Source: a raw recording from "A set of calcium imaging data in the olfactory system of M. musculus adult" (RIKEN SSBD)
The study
In vivo two-photon GCaMP imaging at several levels of the adult mouse olfactory system, comparing activity during nasal airflow (natural breathing, artificial sniffing or continuous flow) and during odors at several dilutions.

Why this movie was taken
It is one trial of a series on mechanosensory (airflow) responses, not chosen for what it shows. It films olfactory sensory neuron cell bodies in the olfactory epithelium; the site and use of an unnamed odor are inferred from the folder name 'OE_odor'. The GCaMP variant is not recorded. Artificial sniffing is inferred at one cycle per 0.6 s. Stimulus times are not recorded; odor onset near 49 s is inferred from sampled trials of the series. Both panels show the same 509 x 24 µm strip, 0.66 µm per pixel. Top: fluorescence (gray). Bottom: dF/F against the mean of 42-47 s: black no change, red +18%, yellow +48%, white +90% or more, blue -15%, cyan -30%. The 282 frames, 0.106 s apart, each average 3 scans and cover 30.0-59.8 s of a 60 s recording. Motion and bleaching are uncorrected, and airflow may move the tissue.

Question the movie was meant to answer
Does fluorescence in these cell bodies change during artificial sniffing and around the probable odor period, and if so where and when?

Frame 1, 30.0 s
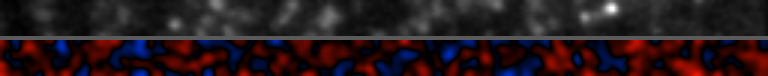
Olfactory sensory neurons line the nasal cavity, each sending a dendrite with cilia into the mucus and an axon to the olfactory bulb. From other work, each mature neuron typically expresses one odorant receptor type. Receptor binding raises cAMP through Golf and adenylyl cyclase III, opening cyclic-nucleotide-gated channels; calcium enters, calcium-gated chloride channels amplify the current, and spikes bring calcium into the soma, where GCaMP reports it. Some of these neurons also respond to airflow pressure, apparently through the same cAMP cascade, so each sniff could drive them without added odor. The trial asks whether these cell bodies respond to inferred 0.6 s sniffs, and whether a probable odor near 49 s adds to that.

The epithelium now shows no clear response confined to particular cells. Rounded somata of unequal brightness, with one standing out, sit in a dim background; resting brightness depends on GCaMP expression and focus as well as calcium, so the bright cell need not be active. Relative to the 42–47 s reference, small patches of increase, mostly modest, mix with decreases and do not clearly outline somata. The slight excess of increases could be sniff-driven calcium, but bleaching before the reference, noise or tissue movement explains it equally well; one frame cannot decide.

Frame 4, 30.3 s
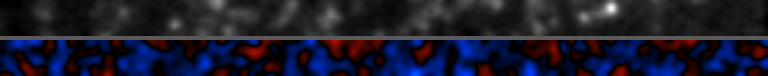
The olfactory sensory neurons still show no response that can be assigned to particular somata. Increases and decreases stay mixed until 30.2 s, then decreases spread along most of the strip by 30.3 s, in the dim background as well as over cell bodies, while the somata keep their places and relative brightness.

A calcium fall after a sniff-driven rise is possible, since 0.3 s is half the inferred cycle. But neurons expressing different receptors would not be expected to fall together within about 0.1 s, and somatic GCaMP signals usually decay more slowly. A small shift in focus as airflow moves the tissue is more likely, though fluctuating excitation or noise could also contribute. Sniff-driven calcium would need to recur in the same somata at the 0.6 s rhythm.

The fall below the later reference also weakens my earlier suggestion that bleaching explained the excess at 30.0 s.

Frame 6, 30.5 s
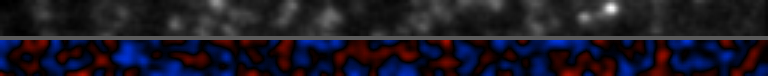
The olfactory sensory neurons still give no calcium response that can be assigned to particular cell bodies. The widespread decrease persists at 30.4 s, then partly reverses by 30.5 s, when weak increases and decreases are again mixed along the strip. The brightest soma and its dimmer neighbour keep their places and much the same brightness, and patches of increase seen at 30.4 s mostly do not stay over the same cells into 30.5 s. A neuron that had just fired would be expected to hold its somatic GCaMP signal across several of these frames.

The quick, shared return adds some support to a small focus shift or fluctuating excitation over a calcium change, with noise producing the patchwork. The dip lasts roughly 0.2–0.3 s, so airflow moving the tissue once per inferred 0.6 s sniff could fit, but a single dip cannot establish a rhythm; a similar dip near 30.9 s would strengthen that idea.

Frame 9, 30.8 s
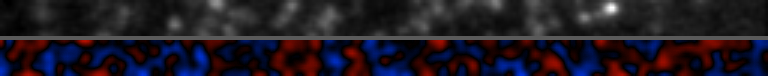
The olfactory sensory neurons may be caught in a shared, sniff-paced fluctuation, but no individual cell body shows a clear calcium response. Weak increases outnumber decreases at 30.6 and 30.7 s, in the dim background as well as over somata, then the two are mixed again by 30.8 s. The brightest neuron does not stand out in this rise: it goes from about 6% below reference at 30.4 s to about 3% above at 30.6–30.8 s, following the tissue around it, and stays in place.

The slight excess at 30.0 s, the dip at 30.3–30.4 s and this new excess would fit one 0.6 s cycle, making noise alone a somewhat less likely explanation, though one cycle is not a rhythm. Airflow shifting the epithelium through the focal plane is probably the simplest cause. Sniff-driven calcium in many neurons, including out-of-focus ones, remains possible, but the signal fades within about 0.1 s, faster than somatic GCaMP usually decays. Another shared dip near 30.9–31.0 s would support the cycle.

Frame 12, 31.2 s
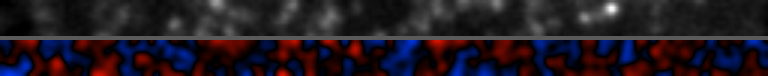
The shared fluctuation across the olfactory epithelium has come round again, which strengthens a sniff-paced cycle without showing that the sensory neurons are firing. Decreases spread over much of the strip at 31.0 s and are broadest at 31.1 s, in somata and dim background alike; by 31.2 s slight increases predominate. This dip follows the one at 30.3–30.4 s by about 0.6–0.7 s, marginally later than I predicted but compatible with the inferred sniff at this frame rate. Two dips are still few, and the animal's own breathing could move the tissue at a similar pace.

The brightest neuron and its neighbour dim with their surroundings by about 7%, then recover without moving sideways noticeably. Recovery within about 0.1 s across many cells still favours tissue movement in depth, or varying excitation, over somatic calcium. However, a pure focus shift should brighten some somata while dimming others, so this largely one-way dimming makes that explanation less complete. One dim soma cut by the strip's edge may be separate: once the shared swing is set aside, it stays several percent above reference, perhaps from weak spontaneous calcium; no soma shows a strong, sustained rise.

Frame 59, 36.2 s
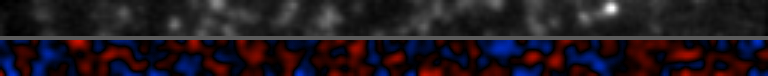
The olfactory sensory neurons are in much the same state five seconds on: the shared fluctuation continues, and no cell body has built up a strong calcium signal of its own. Decreases spread across somata and dim background at 35.1–35.3 s and again at 35.7–35.8 s, with increases predominating at 35.4 s and from 36.0 to 36.2 s. The two dips begin about 0.6 s apart and fall roughly where those from 30.3 s would land after repeated 0.6 s cycles, which strengthens the case for sniff pacing, although the sniff itself is not recorded. The dim soma at the strip's edge, 5–9% above reference until about 33.5 s net of the shared swing, has mostly subsided; a small spontaneous calcium rise could do this, and so could slow tissue drift.

The brightest neuron and its neighbour keep their places and resting brightness, so the epithelium has not drifted much as a whole. Speed alone does not exclude calcium: in awake mice, somatic signals of these neurons can follow individual breaths (PMC9354957). But tissue without resolved somata takes part in the swing, with the cells. Tissue movement or varying excitation therefore remains likelier, with a weak calcium response possibly hidden beneath it.

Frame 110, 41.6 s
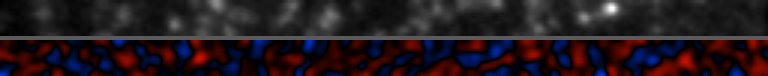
The olfactory sensory neurons remain in the same state about nine inferred sniffs later: the epithelium keeps its shared, small fluctuation, and no soma has developed a lasting calcium rise. Decreases predominate in cells and dim background at 40.5–40.7 s and 41.1–41.2 s, and increases at 40.8 s and by 41.6 s. These dips again come about 0.6 s apart, close to where the earlier timing would place them. Such regularity favours the artificial sniff over variable breathing as the pacemaker, though regular breathing is not excluded.

The brightest neuron and its neighbour hold their places and resting brightness, so drift and bleaching appear small. Airflow-linked tissue movement remains the likelier cause, with weak synchronous calcium still possible. If sniffing held calcium steadily raised, the 42–47 s reference would probably include that level and hide it; only a change in sniffing, or added odor, could reveal it.

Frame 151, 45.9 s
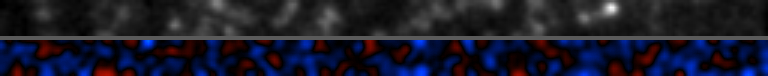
The olfactory sensory neurons still follow the shared, sniff-paced fluctuation, with no cell body building a calcium signal of its own. Decreases predominate in somata and dim background at 44.7–44.8 s, again by 45.3–45.5 s and again at 45.9 s, with increases predominating at 45.1–45.2 s and 45.6–45.8 s. The cycle has held at 0.60 s since 30.0 s, and in three other trials of this field it falls at the same moment of the recording, so a machine-driven sniff, not free breathing, almost certainly sets the pace.

Single swings look patchy because each change is small, but averaged over the cycles the pattern is stable. Nearly all the tissue rises and falls together by about 2% either way; one flank of the brightest neuron and a few somata reach 5–7%, and a few small spots swing slightly the opposite way. Background and somata share one phase and sideways shifts stay near 0.1 µm, so varying light or small tissue movement remains likelier, although weak calcium in airflow-sensitive neurons could contribute. The balance around zero is no evidence of rest, because these moments lie inside the reference window. The brightest neuron and its neighbour give a stable baseline before the probable odor; an odor response should outlast a cycle in particular somata.

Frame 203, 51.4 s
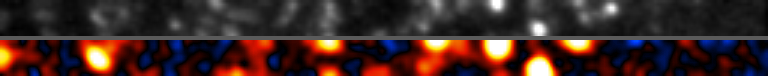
A sparse subset of olfactory sensory neurons now holds high somatic calcium, the first strong response assignable to particular cells. Seven somata, most of them cut by the strip's edge, start rising within about 0.3 s of each other, at 48.4–48.7 s, and the strongest take nearly 2 s to approach their peaks. By 51.4 s six reach the +90% ceiling at their centres, and two of these, dim before, rival the brightest neuron. That neuron barely changes, so resting brightness did not predict response, and a focus shift cannot easily explain such large, selective rises. About six weaker cells begin roughly half a second later and gain some 25–30%; they may be less sensitive or partly out of focus.

The rise outlasts several cycles, as an odor response should; receptor-driven cAMP signalling and spiking in neurons with matching receptors probably underlie it. The same somata rise at nearly the same time in three other trials of this field, so they answer something timed in the trial rather than firing spontaneously. The tissue's sniff-rate swing keeps its pace and size through the onset, which weighs against a stronger airflow pulse recruiting mechanosensitive neurons. The odor and its timing remain inferred.

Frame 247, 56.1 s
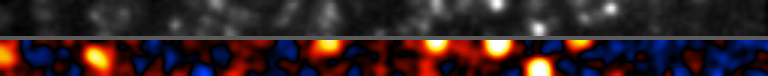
The same sparse set of olfactory sensory neurons still holds raised somatic calcium nearly five seconds later, but the cells now follow different time courses. All seven main responders remain above reference throughout 54.9–56.1 s. Three edge-cut somata climbed on to peaks around 52–54 s and still hold nearly all of the rise they had at 50.3–51.4 s. The two strongest keep roughly four-fifths of theirs by raw brightness, although both still exceed the change scale; the responder lying wholly inside the strip keeps about two-thirds, and the edge soma nearest the brightest neuron about half. The weaker cells keep about a third to three-fifths. The brightest neuron barely changes, which makes bleaching or drift an unlikely cause.

Signals still climbing after 51.4 s imply that calcium entry continued in at least those cells. The decline in the others could reflect adaptation, in which calcium–calmodulin desensitizes the cyclic-nucleotide-gated channels (PMC12549891), or the odor being withdrawn and slowly clearing from mucus; without stimulus times, these cannot be separated.

The tissue still dips near 55.0, 55.5–55.7 and 56.1 s, so the sniff-like pacing persists. Weaker responders dim somewhat with those dips, which may simply be shared movement.

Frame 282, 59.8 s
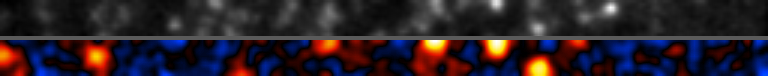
The responding olfactory sensory neurons are losing somatic calcium, but none of the seven has clearly returned to reference before the recording ends. By 59.2–59.8 s the edge soma nearest the brightest neuron keeps about a quarter of the rise it had at 50.3–51.4 s, and the responder lying wholly inside the strip about a third. One of the two strongest has lost more than half and now falls mostly below the scale's ceiling; the other keeps about half, and a neighbouring edge soma nearly four-fifths. This slow loss exceeds the sniff-rate swings and spares the brightest neuron, arguing against bleaching or a general focus drift.

Calcium extrusion is probably outpacing a shrinking entry. Odor clearing from mucus could release lower-affinity receptors first, or adaptation could differ between cells; the unrecorded odor offset leaves these unresolved.

Shared dips at 58.6, 59.3 and 59.7–59.8 s keep the earlier rhythm, so the decline probably does not reflect sniffing having stopped. The wholly visible responder swings with each sniff by only 2–3% of its brightness, no more than silent neurons do. Four responders cut by the edge ripple by 6–9%, in step with the background, so small tissue movement could produce it, though sniff-by-sniff calcium is not excluded. The trial thus shows a selective, sustained response around the probable odor, but no clear sniff-locked calcium in individual somata.

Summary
Olfactory sensory neurons convert receptor binding into cAMP, channel opening and spiking, and the resulting somatic calcium brightens GCaMP. From other work, airflow pressure can feed into the same cascade (PMC7198493). From 30.0 to about 48 s, no soma showed a strong, lasting calcium rise; one dim edge soma sat slightly high until about 33.5 s. The whole epithelium, somata and dim background alike, instead swung by about 2% either way every 0.60 s, probably because airflow moved the tissue or altered the light reaching it or collected from it.

Seven scattered somata then responded, starting together at 48.4–48.7 s, and about six weaker cells followed roughly half a second later. In the kymographed neuron the centre passed the +90% ceiling by about 49.6 s and the signal stayed near it until about 53 s. Most other cells, including the brightest at rest, changed little. Calcium then relaxed slowly and unequally, but all seven remained raised at 59.8 s, some only weakly. Matching odorant receptors probably selected these neurons; calcium extrusion, adaptation and odor clearance could all contribute to the decline.

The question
Partly. Fluorescence clearly changes around the probable odor period: seven separate somata, four of them grouped over roughly 100 µm, rise at 48.4–48.7 s, slightly before the inferred 49 s, and most are falling by 54.9–59.8 s. Three other trials of the same field show the same cells responding at nearly the same time, so the response is tied to the trial's timing rather than spontaneous. Without stimulus records, an odor cause is likely but unproven.

For sniffing, the movie does not give a clear answer. The 0.60 s swing keeps the same phase across trials, so a machine sets it. Its pattern is stable and stronger in a few somata, but background and cells move in one phase, and the wholly visible responder swings no more than silent cells. Movement could hide weak responses, and steady sniff-driven calcium would be absorbed into the reference.

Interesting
Responders relax unequally: by 59.8 s the edge soma nearest the brightest neuron keeps about a quarter of its rise, while a neighbouring edge soma keeps nearly four-fifths. This could mean different receptor affinities or adaptation. I am confident of the difference, since it repeats in other trials, less so of its cause. Repeated trials across known concentrations, with logged odor offset and unsaturated traces, would test it.

The brightest resting neuron stays silent while dimmer somata respond. It may express an unmatched receptor, have unusually high GCaMP, or be unhealthy. Its lack of response here is fairly certain. An odor panel, followed by forskolin to raise cAMP directly, would separate these.

The calcium rise takes nearly 2 s in the strongest responders, spanning about three sniffs, and is smooth in the kymographed neuron, whereas several edge-cut somata ripple in step with the shared swing. Odor accumulating in mucus, or slow GCaMP smoothing each sniff's input, could explain the slow climb; movement across the edge could explain the ripples. My confidence is low. Comparing continuous flow with sniffing, with airflow recorded and motion corrected, would test it.

